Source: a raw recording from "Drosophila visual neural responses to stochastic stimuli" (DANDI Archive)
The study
The authors alter ion channel expression in single cell types of the fly's motion-detection circuit and ask how the timing of excitatory and inhibitory inputs sets the speed tuning of the direction-selective T4 (light edge) and T5 (dark edge) neurons. Mi1 is one of the excitatory inputs to T4.

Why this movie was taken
It is one of many recordings comparing manipulated flies with genetic controls. By its label, this female is a control with the Mi1 driver but no manipulation. T4 and T5 in the optic lobe carry GCaMP6f (brighter when calcium rises), imaged by two-photon at 930 nm. Left: fluorescence. Right: dF/F against each pixel's 25th percentile, -41.4% (black) to +490.4% (white), dim pixels damped. The clip covers 0 to 59.69 s in 195 frames, each averaging 4 raw frames (about 0.31 s; 13 Hz is assumed, as the series header says 3 Hz). It is only the first 780 of 12762 raw frames. The session included sine-wave gratings, but what was shown during the clip and when is not stored. Frames appear already motion-corrected, so black margins and jumps can occur; stripes or uniform flicker are probably stray stimulus light. No scale; orientation may be rotated or mirrored.

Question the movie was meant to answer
Does calcium in T4 and T5 neurons of a control fly change during a visual stimulus session, and if so where and when?

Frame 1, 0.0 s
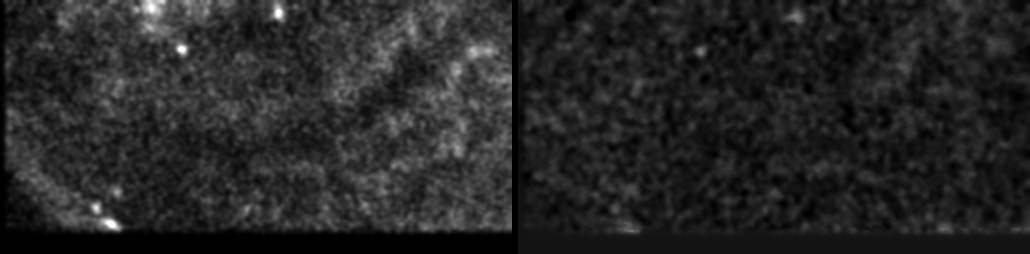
T4 and T5 neurons compute the direction of local motion in the fly's optic lobe. T4 dendrites in the medulla collect light-edge signals from cells such as Mi1, T5 dendrites in the lobula collect dark-edge signals, and both send axons into the lobula plate, where four layers each carry one preferred direction. Other work shows that excitation and inhibition from neighbouring points in space reach each dendrite with different delays. Motion in the preferred direction therefore depolarises the cell and opens voltage-gated calcium channels, while opposite motion is suppressed. The timing of those inputs should set which speeds work best, and this unmanipulated Mi1-driver fly supplies the normal reference.

At the start the population is near its resting calcium. GCaMP6f shows a dim, grainy neuropil with broad, faint bands separated by a darker gap, probably neighbouring neuropils or layers, though which is which cannot be settled from this frame. The dF/F map is almost uniformly low, and the close-up holds only noise-like mottling, with no layer or column standing out. A few bright puncta are only slightly raised in dF/F, so most of their brightness is steady, perhaps from dense indicator, high resting calcium or autofluorescence. Either no effective motion is being shown, or it is not driving these cells.

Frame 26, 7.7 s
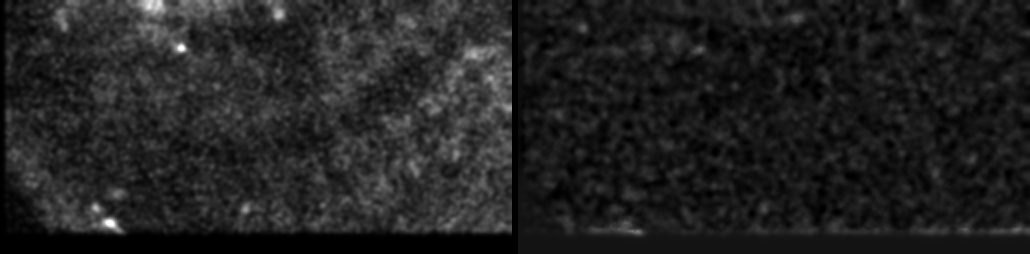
The T4 and T5 population settles toward resting calcium over these first eight seconds. A weak, diffuse rise over the tissue, clearest in the central neuropil around 1.2 to 1.5 s, fades by about 2.5 s, and after that no layer or column of GCaMP6f brightens and stays bright. The rise is larger than the small change in background light outside the tissue, and two other flies of this dataset also start slightly raised, so it is probably the end of an earlier response in which calcium was still being cleared, though a focus change could contribute. A curved strip of neuropil beside the dark gap keeps its outline throughout, so its brightness probably reflects densely packed labelled processes rather than activity.

In other work, T5 cells can also depolarise to stationary flashes, but motion in the preferred direction drives these cells best (PMC6917495). A quiet baseline therefore fits a blank or static screen, though weak or unsuitable motion would look the same. The bright puncta persist; their flickers in dF/F come with small vertical shifts of the image, supporting a steady source. The thin dF/F line at the tissue's cropped border comes from frame alignment, not calcium.

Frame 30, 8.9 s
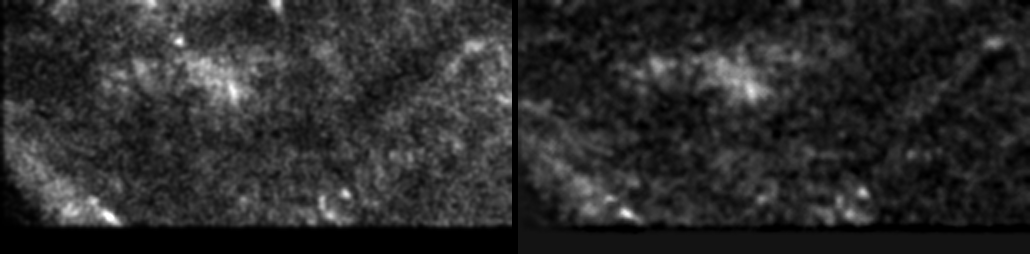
T4 and T5 neurons leave their quiet baseline here: calcium climbs in two separate parts of the neuropil within about a second. A central patch is barely raised at 8.3 s, clear at 8.6 s and brighter and wider by 8.9 s, when a second spot beside it joins. A band along the tissue edge rises over the same frames. GCaMP6f can respond within a few hundred milliseconds, so the continued spread suggests sustained drive recruiting more processes.

The likely cause is effective motion depolarising cells and opening their calcium channels, with responses confined to groups sharing a preferred direction or a region of visual space. Without stimulus timing, a fly movement or spontaneous activity remains possible. The tissue shifts during the rise, so the thin dF/F edge beside the dark gap and the new ring of puncta may partly reflect movement or a focus change; the broad central patch is harder to explain that way.

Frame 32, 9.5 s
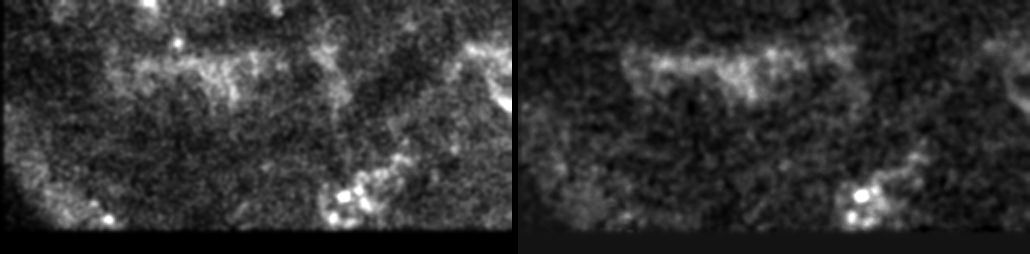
T4 and T5 activity is now redistributing rather than rising everywhere. In the central neuropil, calcium fills in between the two earlier patches, so by 9.5 s they form one continuous band, while the original hot spot softens slightly. The band along the tissue edge falls back over the same frames. A fixed layer with neighbouring columns recruited in turn, as a moving pattern crosses their receptive fields, would produce this, but the stimulus is unknown.

The ring of puncta changes fastest: two spots jump to near the top of the dF/F scale by 9.2 s, then a beaded strand leading away from them brightens by 9.5 s. Bouton-like swellings along active neurites could look this way, with calcium entering through voltage-gated channels. However, new spots and a sharply bright rim at the far tissue edge appear together, so a depth shift bringing densely labelled processes into focus is a serious alternative. The broad central band remains the better evidence of calcium entry.

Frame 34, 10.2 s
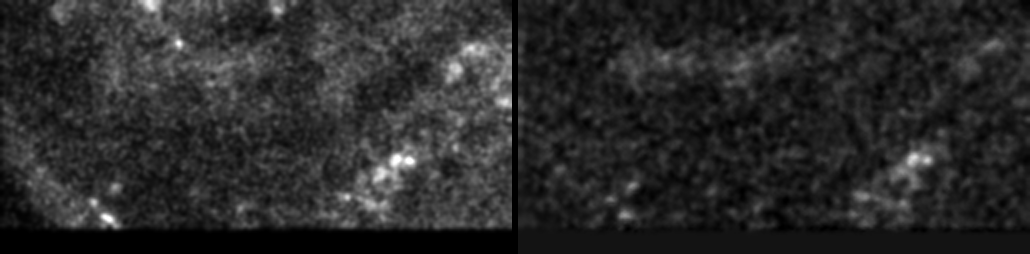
T4 and T5 processes in the central neuropil are losing the calcium they gained, so the response looks like a transient of about one and a half seconds. The band dims along its whole length at 9.8 s, with a patch and a short process extending from it holding longest, and only a faint trace remains by 10.2 s. Drive has probably ended or weakened: voltage-gated channels close, pumps and buffers clear calcium, and GCaMP6f can follow within a few hundred milliseconds. A stimulus ending, or a pattern leaving these receptive fields, would fit, but the timing is unknown.

The puncta do not fade together. The two nearest the cropped border weaken while a pair at the far end of the strand brightens at 9.8 s, then falls in dF/F by 10.2 s. Sequential activation is possible, but the bright far rim disappears and paired bright and dark spots appear at the opposite tissue edge, so movement or refocusing probably contributes and may also hasten the band's fading.

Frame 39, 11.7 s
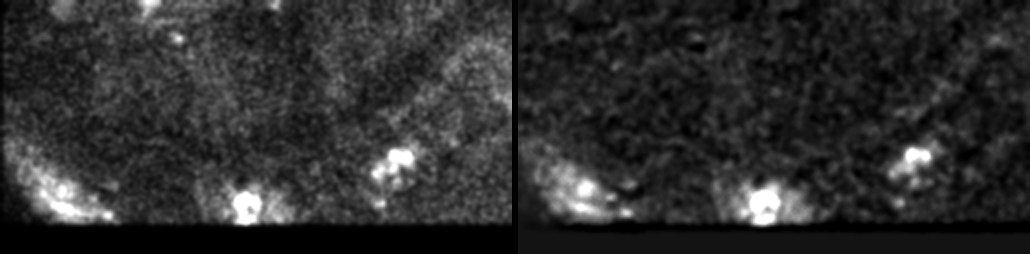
T4 and T5 calcium now moves through the neuropil instead of rising in one place. The central band is gone by 10.5 s. A small patch then appears on the side nearer the tissue edge at 10.8 s, and at each later step activity lies further along a diagonal path toward the cropped border. It is weak until 11.1 s, then intensifies sharply into a dense spot near the top of the dF/F scale at 11.7 s, while earlier positions fade.

T4 and T5 arrays are retinotopic, so an edge crossing the visual field would recruit neighbouring columns in turn like this, each opening its calcium channels briefly. The tissue-edge band brightens again from 11.4 s, and the strand's puncta dim by 11.1 s then rebound, perhaps through separate receptive fields or layers.

The steady puncta barely shift, making sideways movement an unlikely cause. A depth change sweeping through a slanted, densely labelled structure remains possible, and the stimulus is unknown.

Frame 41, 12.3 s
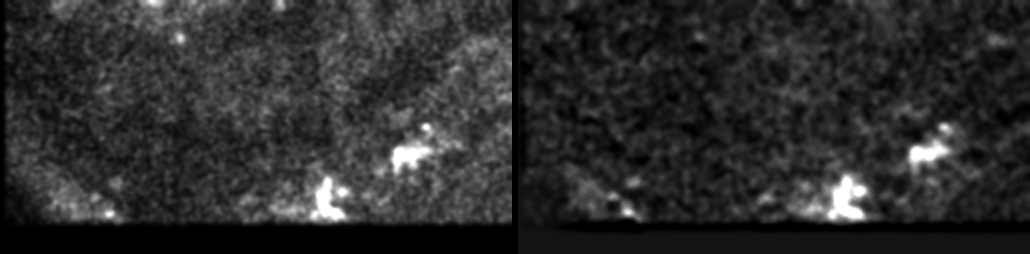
T4 and T5 activity keeps passing from one group of processes to the next, now running along the cropped border toward the puncta strand. The dense spot of 11.7 s fades in place, leaving only its arc-shaped upper part at 12.0 s and a trace at 12.3 s. Its neighbour, already faintly raised, peaks at 12.0 s, then dims as a sharply branched structure just beyond it nears the top of the dF/F scale. Each group seems to have its own brief calcium rise and clearance, as expected if a moving edge drives retinotopic neighbours in turn. The branched shape could be the arbor of one or a few cells.

The strand shows a smaller shift: its end nearest the border fades while a new punctum lights at the far end. The tissue-edge band also falls, so it does not share the border group's timing.

A steady punctum elsewhere stays put, again arguing against sideways movement; sweeping refocus through a slanted structure remains possible.

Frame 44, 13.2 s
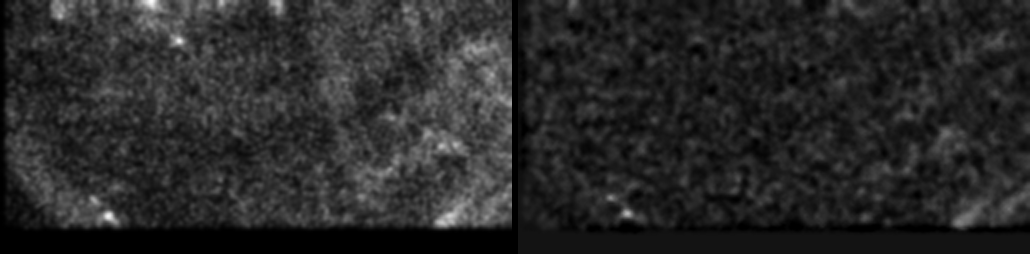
T4 and T5 processes along the cropped border and in the puncta strand lose their calcium almost together, ending this sequence of handovers. Both the branched arbor and the strand drop steeply by 12.6 s, break into faint pieces by 12.9 s and are nearly at baseline by 13.2 s. Channel closure and calcium clearance, reported by GCaMP6f within a few hundred milliseconds, could explain this if the drive stopped for both groups.

One more group joins before the end. Processes beside the dark gap rise at 12.3 to 12.9 s, about as strongly as that region did at 9.5 s, and fade by 13.2 s. They lie just beyond the arbor in the direction the activity was travelling, so they are probably the last columns the pattern reached. A thin process reaching from the arbor toward the strand appears at 12.6 s, then fragments lie between them at 12.9 s. A rim at the far tissue edge brightens by 13.2 s, so a depth shift may speed the loss. The puncta in the opposite tissue-edge band look brightest in dF/F at 12.9 s, but this follows a vertical shift of the image and their aligned fluorescence hardly changes, so it says nothing about their calcium.

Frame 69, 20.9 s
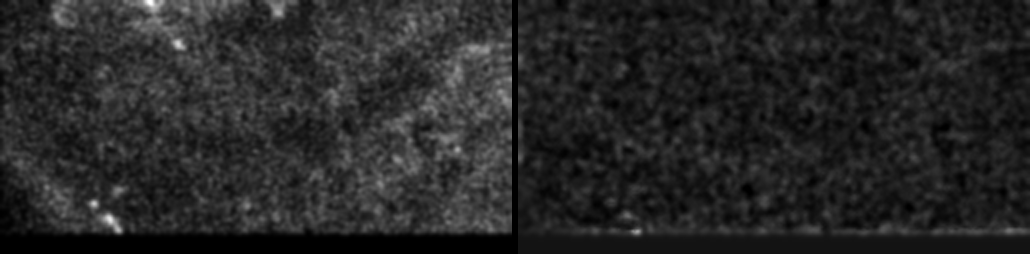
T4 and T5 neurons show no second response like the 8.6 to 13 s episode, and by 18.5 to 20.9 s their dF/F holds only noise with no patch, band or cluster. Background light outside the tissue, however, has roughly doubled since the first eight seconds and stays high. This fits stray light from a screen that brightened during the episode and is now bright but still. Without motion, synaptic input falls, calcium channels stay closed and pumps hold calcium low, although brief responses could have been missed. If so, the earlier handovers accompanied a brightening pattern, probably a light edge, which in other work drives T4 rather than T5 (PMC5582866).

Early in this interval the tissue itself appears to move. The far-edge rim becomes several parallel streaks with thin lines beyond it at 14.5 s, then is gone by 15.7 s. The steady puncta gain bright dF/F with dark partners, and the puncta in the opposite tissue-edge band brighten similarly at 17.2 s as the cropped border shifts back. Displacement and refocusing explain this better than calcium entry. The movement comes after the handovers, when activity crossed about two fifths of the imaged width while the image shifted sideways by less than one percent of it.

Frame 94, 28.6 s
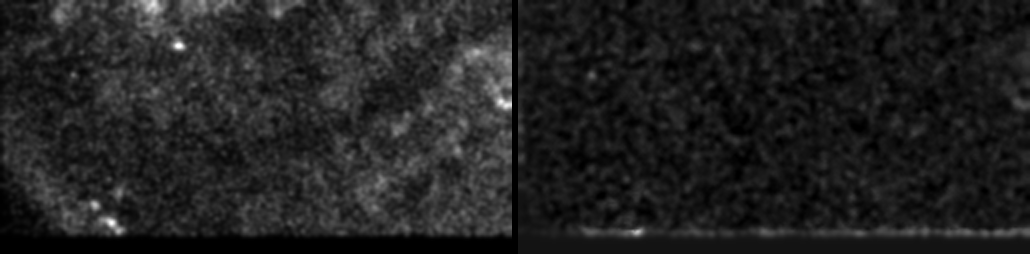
T4 and T5 processes become active again in a weaker sweep that runs from near the curved tissue edge toward the dark gap, the same way as the 10.8 to 12.6 s handovers. A compact spot rises alone at 23.1 s close to where that earlier path began, while nearby puncta stay steady. By 23.7 s the activity lies nearer the cropped border, and by 24.0 to 24.6 s it is a broad patch that has moved on through the neuropil, crossing about a quarter of the imaged width in 1.5 s, nearly the earlier pace. Each position clears as the next rises, as expected when an edge drives retinotopic neighbours in turn and each opens its calcium channels briefly.

From 24.9 to 26.2 s fainter patches beside the dark gap and near the cropped border follow, and they fade to baseline by 27.4 to 28.6 s. Background light outside the tissue falls by about half from 20 to 25 s, which fits a screen going dark. A dark edge is therefore the likely stimulus, and T5 cells, which in other work prefer brightness decrements (PMC5582866), the likely responders, though neither was recorded here.

The cropped border and the puncta shift up and down at times, but the image moves sideways by less than one percent of its width during the sweep, so displacement does not explain it. A small ring beside the outer image edge at 28.6 s is bright but only slightly raised in dF/F.

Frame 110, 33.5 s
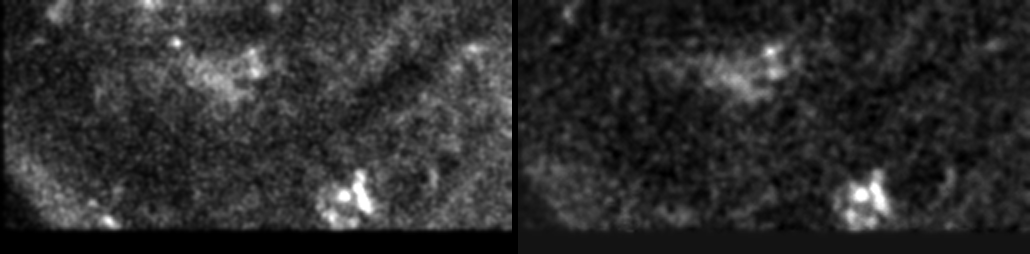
T4 and T5 neurons stay near resting calcium until about 32 s, then respond strongly in two separate groups. A few weak, scattered patches at 32.6 s may be the first sign. By 33.5 s a broad central patch with brighter puncta on one side has risen, and a cluster of rounded spots and short thick processes at the cropped border nears the top of the dF/F scale. Effective motion opening calcium channels in cells that share a preferred direction or region of visual space would explain this.

The tissue-edge band also rises slightly, so the pattern resembles the start of the 8.6 s episode. Such a recurrence makes a repeated stimulus more plausible, though two episodes without stimulus timing cannot establish it. The compact border cluster probably reflects arbors or boutons of few cells.

The tissue shifts slightly beforehand and the steady puncta dim, so refocusing may sharpen the border cluster; the broad central rise better supports calcium entry.

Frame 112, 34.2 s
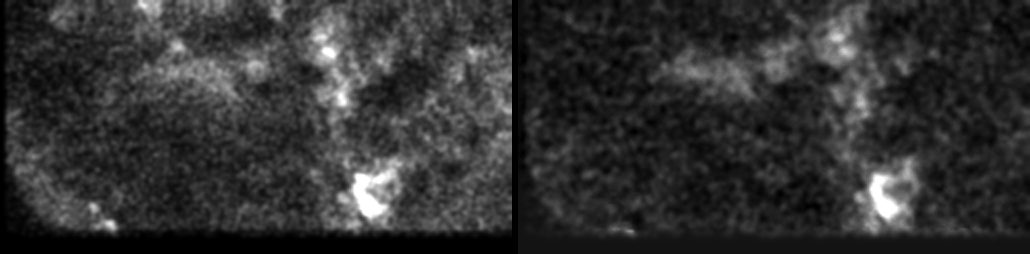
T4 and T5 activity is spreading and shifting into neighbouring processes. By 33.8 s the central response has lengthened into a band, and a new patch has risen between it and the dark gap. At 34.2 s the band and its puncta are losing calcium while that patch brightens and a column of weaker spots extends from it toward the border cluster. Rise in one group as its neighbour falls fits retinotopic cells driven in turn by a moving pattern, with calcium channels opening and closing locally, though the stimulus remains unknown.

The border cluster shifts the same way: its rounded spot fades by 34.2 s, the thick process beside it stays near the top of the dF/F scale, and fainter processes on the far side complete a loop around a dark centre. These may be adjacent branches or arbors becoming active.

A steady punctum near the band hardly moves but blurs, so slight refocusing may add to the loop; opposite changes in neighbouring groups better support calcium signals.

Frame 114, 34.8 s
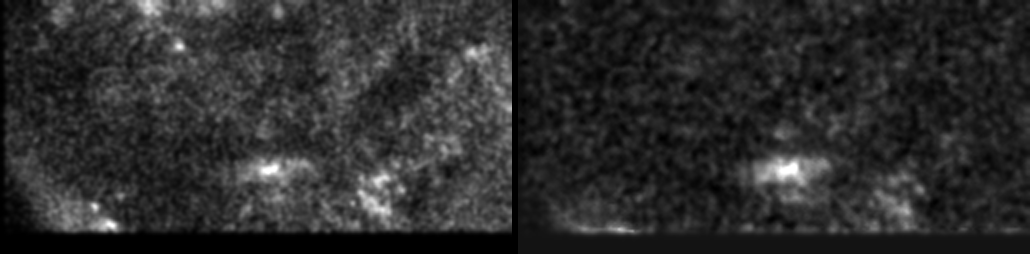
T4 and T5 activity is passing to a new group of processes while the earlier responders lose their calcium. The patch beside the dark gap collapses to a thin streak by 34.5 s and the central band fades more gradually; both are gone by 34.8 s. The border cluster breaks into dim pieces in place. Meanwhile, processes on its central side, quiet at 34.2 s, show a patch and a slanting strand at 34.5 s, then a dense spot with fainter wings near the top of the dF/F scale. Local calcium channel opening in one retinotopic group as drive leaves others would explain this.

The dense spot recalls the 11.7 s handover, but here the border cluster peaked first, so this is not a simple replay of one sweep. A steady punctum keeps its position but sharpens as the band vanishes, so refocusing probably hastens some losses and may shape the new spot. Without stimulus timing, the cause stays open.

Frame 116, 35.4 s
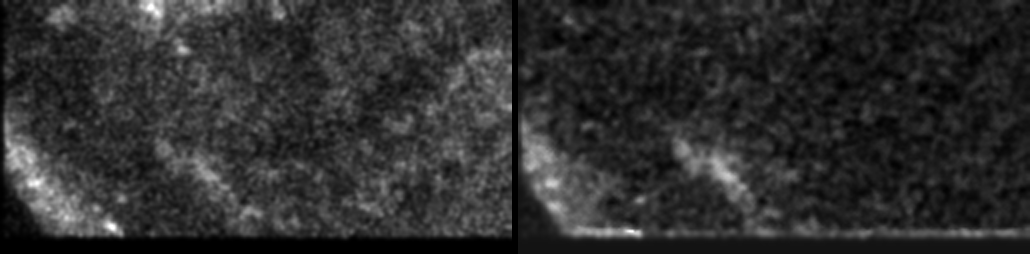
T4 and T5 activity keeps travelling away from the border cluster toward the curved tissue edge, the reverse of the 10.8 to 12.3 s handovers. The dense spot drops sharply by 35.1 s and becomes a broad, dimmer wedge reaching past it, then by 35.4 s a slanting streak still closer to the edge, while the border cluster thins to a faint open loop and almost vanishes. Since 34.5 s the active front has advanced about a quarter of the imaged width per second, almost exactly the pace of the earlier sweep. An edge moving steadily the opposite way across the visual field, with calcium clearing behind the front, would produce this.

The front also runs along a strip deeper in the neuropil, farther from the cropped border than the earlier one. In other work, cells preferring opposite directions send their axons to separate lobula plate layers (PMC5582866), so a different T4 or T5 subtype is probably responding. The tissue-edge band brightens strongly over the same frames, and its brightest part shifts away from the cropped border, whereas it moved toward that border at 11.4 to 12.0 s.

The image shifts sideways by less than one percent of its width. A depth change is hard to reconcile with equal speed and reversed direction in both bands, although it may still reshape single structures.

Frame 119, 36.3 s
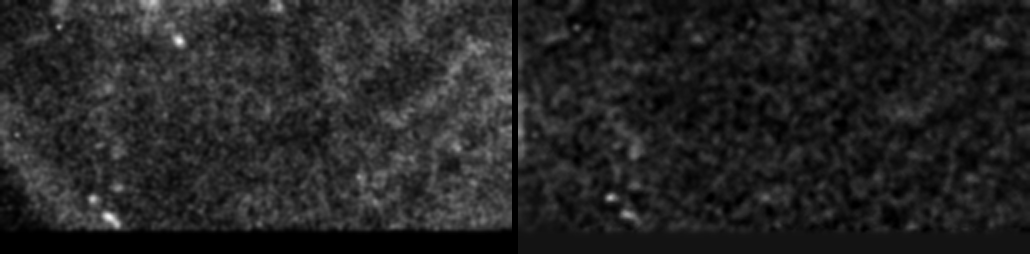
The last T4 and T5 activity in this episode, which began near 33 s, ends here, and the neuropil is close to resting dF/F by 36.0 s. The slanting streak makes one more step toward the curved tissue edge at 35.7 s, dimmer but at the same pace, then disappears within about 0.3 s, leaving only a faint patch. The tissue-edge band fades over the same frames after its peak at 35.4 s. Once the pattern has left these receptive fields, drive stops, calcium channels close and GCaMP6f reports the clearance, as after 13 s.

Background light outside the tissue has been climbing since about 34 s, as it did during the first episode, so a light edge filling the screen is again likely and T4 the probable responder, though the stimulus was not recorded.

The image does shift a little. The steady punctum and the puncta beside the tissue edge move together, and the steady punctum sharpens, so the edge puncta's late dF/F probably reflects displacement rather than calcium entry. The streak's last step is many times larger than this shift and continues a steady advance, so movement does not explain it.

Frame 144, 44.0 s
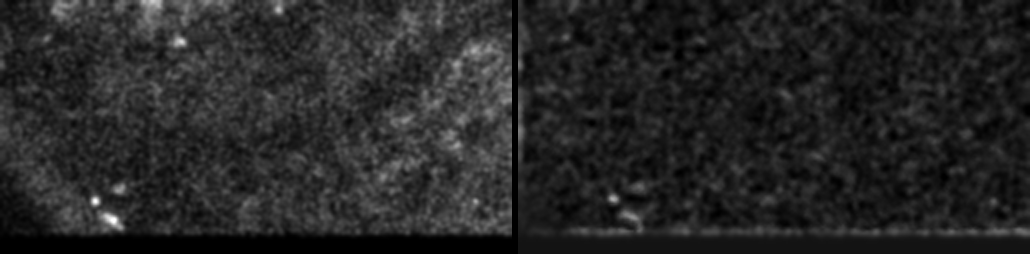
T4 and T5 neurons return to rest after the 33 to 36 s episode and show no new broad response up to 44 s. No neuropil patch, band or border cluster rises above the dF/F mottling. Low synaptic drive would keep calcium channels closed while pumps hold calcium low, as expected for a blank or ineffective stimulus, although brief responses could be missed.

The only clear change is in the puncta beside the curved tissue edge. Their raised dF/F is gone by 37.5 s as the cropped border shifts back, which supports displacement as its source at 36.3 s. They stay near baseline apart from weak flicker, then three rise together at 44.0 s, nearly in place. Local calcium entry in a few boutons is possible, but the steady punctum smears at the same time and the neuropil beyond the dark gap looks coarser without gaining dF/F. Slight movement or refocusing is therefore the more likely cause, unless other processes now join them.

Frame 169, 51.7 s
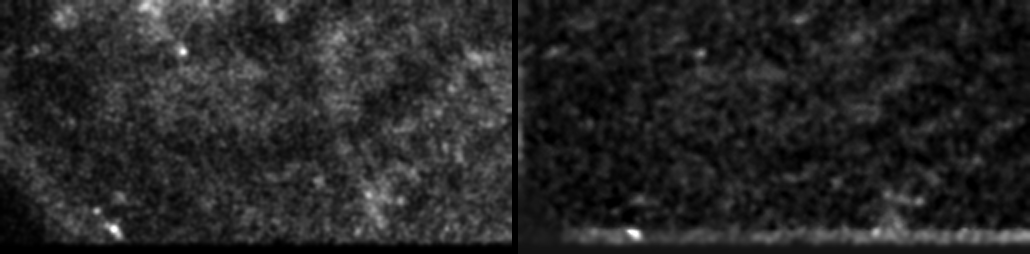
T4 and T5 neurons become active again in a sweep that starts beside the dark gap and runs toward the curved tissue edge, the direction seen at 34.5 to 35.7 s. A branched patch rises beside the gap at 46.5 s. A second lies nearer the cropped border by 46.8 s, moves on by 47.1 to 47.7 s, and becomes a chain of patches and a slanting process at 48.0 s. It ends as a dense cluster near the top of the dF/F scale at 48.3 s, fading over the next second. The front crosses about two fifths of the imaged width in 1.8 s, a pace similar to the other sweeps, so retinotopic neighbours are probably being driven in turn by a moving edge, each clearing its calcium as the next opens its channels.

Background light outside the tissue, high until about 44 s, falls as this happens. A dark edge is therefore likely, and T5 cells the probable responders, although the stimulus was not recorded. Fainter patches linger beside the dark gap at 48.6 to 49.5 s and near the cropped border by 51.7 s, perhaps columns or layers reached later, or spontaneous activity.

The image shifts vertically at 46.2 to 47.4 s, giving puncta dark partners and coarsening the map. It moves sideways by less than one percent of its width, far too little to produce the sweep. The edge puncta's dF/F changes as the border shifts, supporting movement as its main source.

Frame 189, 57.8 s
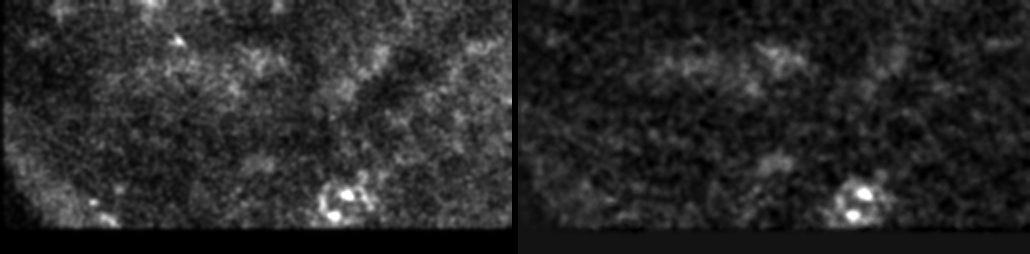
T4 and T5 neurons fall quiet and then respond strongly again in two main groups at once. The border patch of 51.7 s has cleared by 52.6 s, and a short curved process in the central neuropil shows only a faint rise at 53.8 s. The map is then flat until 56.9 s. By 57.8 s a broad central band, a weaker strip along the dark gap and a ring of processes at the cropped border have risen, with two spots in the ring near the top of the dF/F scale.

This onset comes about 24 to 25 s after the one near 33 s, which followed the 8.6 s onset by about as long. Similar places at regular intervals make a repeating stimulus much more likely than spontaneous activity or chance movement, although stimulus-locked fly movement remains possible. The frame barely shifts from 56.9 s and the tissue-edge puncta gain little dF/F, which favours calcium entry through opened channels. The recurring ring is probably a fixed set of arbors or boutons.

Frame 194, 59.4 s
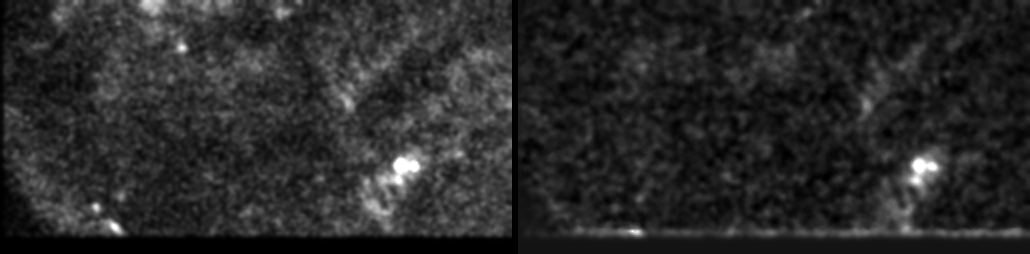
T4 and T5 activity again passes between groups of processes, in the order seen at 9 to 10.5 s. The border ring with its two bright spots breaks up at 58.5 s as fainter patches appear farther from the border, and these condense into two adjoining spots near the top of the dF/F scale by 59.4 s. The same paired spots lit after the same ring at 9.8 to 10.5 s, whereas at 33 to 34 s the border cluster gave way to processes on its other side. A fixed set of arbors or boutons responding to the same stimulus as in the first episode would explain this.

The central band peaks at 58.2 s and is nearly gone by 59.4 s, while the weaker strip beside the dark gap peaks later, at 58.8 s, before fading to a trace. The tissue-edge band also rises and falls, highest near 58.2 s, as it did at the start of the first episode.

Local calcium entry in one retinotopic group, with clearance behind it, would fit a moving pattern. The steady punctum shifts only slightly, and toward the border as the activity moves away from it, so sideways displacement cannot explain the handover. A depth sweep is a weaker explanation, because the same structures recur in the same order; the border line and edge punctum's late dF/F is probably alignment.

